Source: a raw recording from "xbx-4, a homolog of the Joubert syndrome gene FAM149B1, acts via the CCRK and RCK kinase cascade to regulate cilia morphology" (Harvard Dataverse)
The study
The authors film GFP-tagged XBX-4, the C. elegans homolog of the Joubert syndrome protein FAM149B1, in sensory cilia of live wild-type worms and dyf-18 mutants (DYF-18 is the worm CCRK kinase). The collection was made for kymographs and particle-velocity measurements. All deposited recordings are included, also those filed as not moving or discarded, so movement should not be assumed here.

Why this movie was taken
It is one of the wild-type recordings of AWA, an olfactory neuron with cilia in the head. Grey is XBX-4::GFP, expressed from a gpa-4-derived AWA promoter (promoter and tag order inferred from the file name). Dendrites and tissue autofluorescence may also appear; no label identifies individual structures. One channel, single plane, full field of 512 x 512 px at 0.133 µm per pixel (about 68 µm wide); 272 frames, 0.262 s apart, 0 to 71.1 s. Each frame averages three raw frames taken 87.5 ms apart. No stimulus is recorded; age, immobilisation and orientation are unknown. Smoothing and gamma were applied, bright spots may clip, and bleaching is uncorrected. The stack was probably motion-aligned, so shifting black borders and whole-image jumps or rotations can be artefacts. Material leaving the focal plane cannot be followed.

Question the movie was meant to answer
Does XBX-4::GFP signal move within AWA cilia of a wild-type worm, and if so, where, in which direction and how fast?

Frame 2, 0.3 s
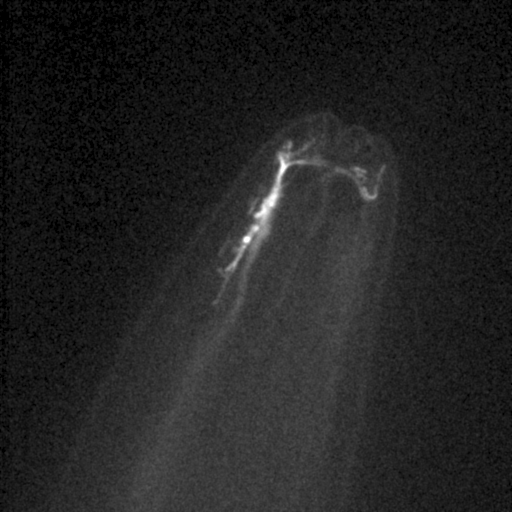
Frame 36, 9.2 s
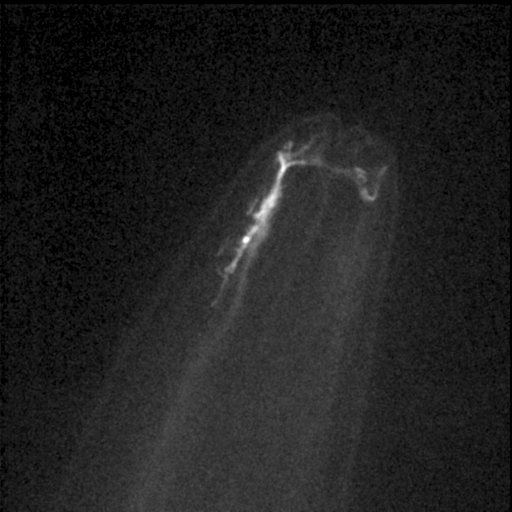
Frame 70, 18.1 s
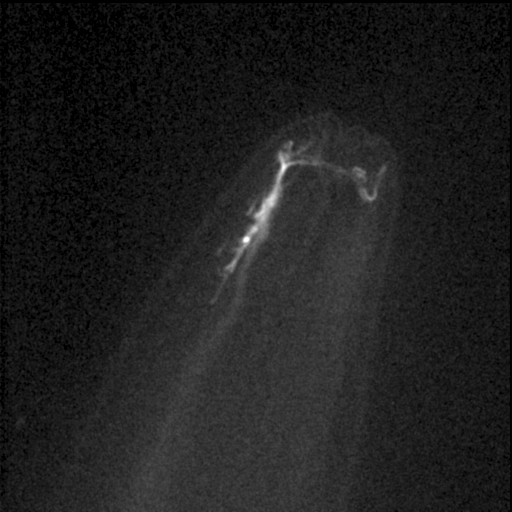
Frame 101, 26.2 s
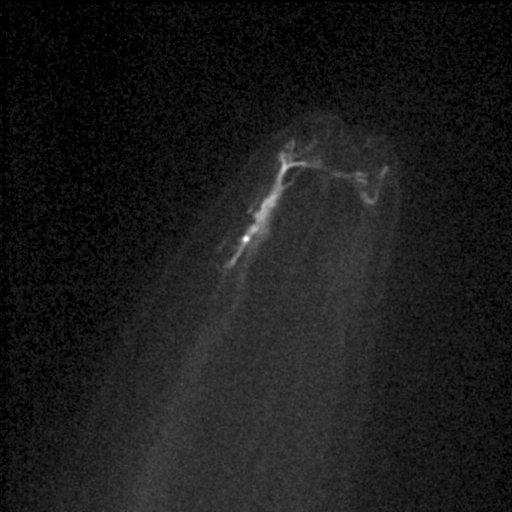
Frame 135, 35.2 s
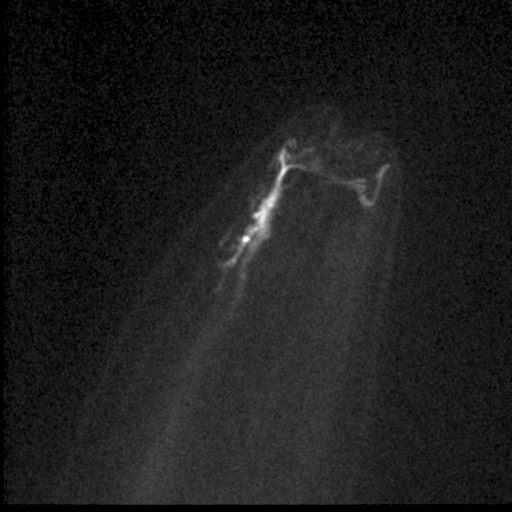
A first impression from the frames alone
A small XBX-4 fraction moves outward, with no matching return stream. My notes record faint pulses, about 10% above their surroundings, moving toward the fork at 0.7-0.85 µm/s in separate stretches up to about 45 s, including after the focus jump at 29.6 s. No reverse stream of similar contrast was found. Known biology: intraflagellar transport runs both ways. Inference: XBX-4 may go out on trains and come back by diffusion, in smaller or dimmer units, or be released at branch ends. A return stream too weak to detect is the main alternative.

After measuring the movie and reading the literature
Outward ciliary traffic outshines a weak return stream
In this worm smell neuron, XBX-4 travels outward along the cilium at about 0.75 µm/s with no visible return, but one sharper recording from a mutant shows dimmer, faster return tracks, so the missing return here may only be a visibility limit.

What could not be tested comes first. No return track was resolved in any of four wild-type movies, no IFT marker was imaged, and diffusion cannot be measured here. The explanation leans on one mutant recording.

AWA is an olfactory neuron with a branched cilium at the nose. The question is whether XBX-4, a regulator of the cilium-length kinase pathway, moves there, and whether its traffic is one-way.

The outward movement is seen. In the front 3-5 µm of the trunk, faint streaks move toward the fork at 0.75 µm/s, with twice as much power outward as inward (2.10, interval 1.54-3.07) in 7 of 7 time blocks and nothing comparable on tissue lines. It survives the focus jump at 29.6 s and vanishes when the region later blurs. The streaks average about 2% contrast, less than the first reader's 10%. Among the other wild types it is clear in one, weak in one and absent in one. Wobble and three-frame averaging are unlikely to produce it, since control lines lack it and unaveraged dyf-18_024 shows such trains.

No return stream stands above controls, but this has a limit. Simulated return trains at 1.6 µm/s and 6% contrast would have shown; at 2-4% they are hidden or marginal. An equally bright return is excluded, one half as bright is not.

Two dyf-18 mutants each have a long thin process with plain outward trains. In one of the two, dyf-18_024, tracks also run back, crossing the outward ones at 1.65 µm/s with about a quarter of the outward peak power, in 7 of 7 blocks. Both streams peak at the same sideways position and occur in both halves of the process, so the return is not light from the adjacent process. Counting single tracks was too unselective to add weight. Dynein-driven return trains in worm cilia move at about 1.7 µm/s with about half the motors of outward trains (PMC5331336). In the other mutant, dyf-18_015, reverse power is raised but forms no separate fast peak, which counts against a uniform return.

My reading, by inference, is ordinary bidirectional intraflagellar transport with a dim return below the limit in this movie (about 68%). Return mainly by diffusion has a precedent in Chlamydomonas kinesin-II (PMC5662288) and is not excluded; nor is a return created by losing DYF-18.

The dataset record states that the authors made kymographs and measured XBX-4 velocities in AWA, so the movement is theirs. The paper could not be opened; whether it reports return tracks is unknown. The useful step is an IFT or dynein subunit imaged in the same cilium, comparing return/outward ratios.

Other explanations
1) Outward on trains, return mainly by diffusion or release at branch ends (the reader's reading). For: asymmetry in wt_053, wt_055 and dyf-18_015, where outward is strong and no distinct return peak is seen. Against: resolved return tracks in dyf-18_024, which show XBX-4 can return as moving units. Diffusion untested. About 0.2.
2) Wild type lacks directed XBX-4 return and DYF-18 loss creates it. For: return seen only in a mutant (1 of 2). Against: that process is longer, thinner and sharper, which alone helps detection. About 0.1, overlapping rival 1.
3) Image artefact for the outward stream (wobble, focus, alignment, 3-frame averaging). For: common-mode striping and drift exist. Against: control and shifted lines lack the peak; speed is stable over blocks; it appears in dyf-18_024, which was not frame-averaged. About 0.04.
4) Return tracks in 024 bleed from a neighbour or alias. Against: same lateral position; the wavelengths used (1.2-6 µm at 1.1 µm/s, below 1 Hz) lie under the 1.66 Hz sampling limit. About 0.05.

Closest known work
Nearest: PMC5331336 (passages opened): GFP-tagged IFT dynein in C. elegans cilia; return trains about 1.7 µm/s with 20-30 motors against 40-50 outward. Same: two directions, fast and dimmer return. Differs: dynein subunit, not XBX-4 and not AWA. Left as possibly new: XBX-4 itself showing this asymmetry in AWA, unless the unopened source paper reports it.
PMC5662288 (passages opened): kinesin-II rides out on trains and diffuses back in Chlamydomonas, precedent for the reader's model; other protein and organism.
PMC11043347 (passages opened): single-molecule entry of motors, dynein and tubulin in worm phasmid cilia; not XBX-4.
PMC11593760 (passages opened): IFT (OSM-6) in AWA scored only in the proximal stalk; no XBX-4 in passages read.
PMC13126320 (passages opened): xbx-4 mutant behaviour; no XBX-4 transport in passages read.
PMC9391949 (passages opened): XBX-4 upstream of DYF-18; no XBX-4 movement in passages read.
PMC3112216 (passages opened): dynein light chains with outward and return tracks at 0.3 s per frame.

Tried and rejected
Kymographs with only a row median removed were dominated by brightness wobble, with near-equal forward and reverse variance; removing row mean and gradient revealed the peak. Rear trunk (1.15), arch2 (0.90), the right-hand U (1.18) and dendrite (0.92) show no clear asymmetry, nor does the upward branch (1.27). A reverse bump near -1.3 µm/s in wt_053 and wt_055 is within controls. wt_055 arch leans slightly inward (0.90), within controls; its dendrite reads 0.79 against a lower control limit of 0.80. The F/B of 0.13 for dyf-18_024 in a check came from drawing the path tip to base; redrawn in a check. Rotated control lines can cross the cilium, inflating limits (wt_055 forward 3.91 against 4.02 measured, so marginal in that test). Single-track counting was poorly selective: dyf-18_024 gave 10 and 11 return tracks at 1.65 µm/s in its two parts but 10 and 7 at the supposed null of -2.3 µm/s (2 and 2 at +2.3), because one broad track passes at several trial speeds; wt_055 gave 12 outward but 10 at +2.3. I therefore rely on spectra, not on track counts. In dyf-18_015 reverse power at 1.1-1.9 is 2.04 x floor (control limit 1.22) but without a separate peak, so it may be leakage from the strong outward stream or a weak return.

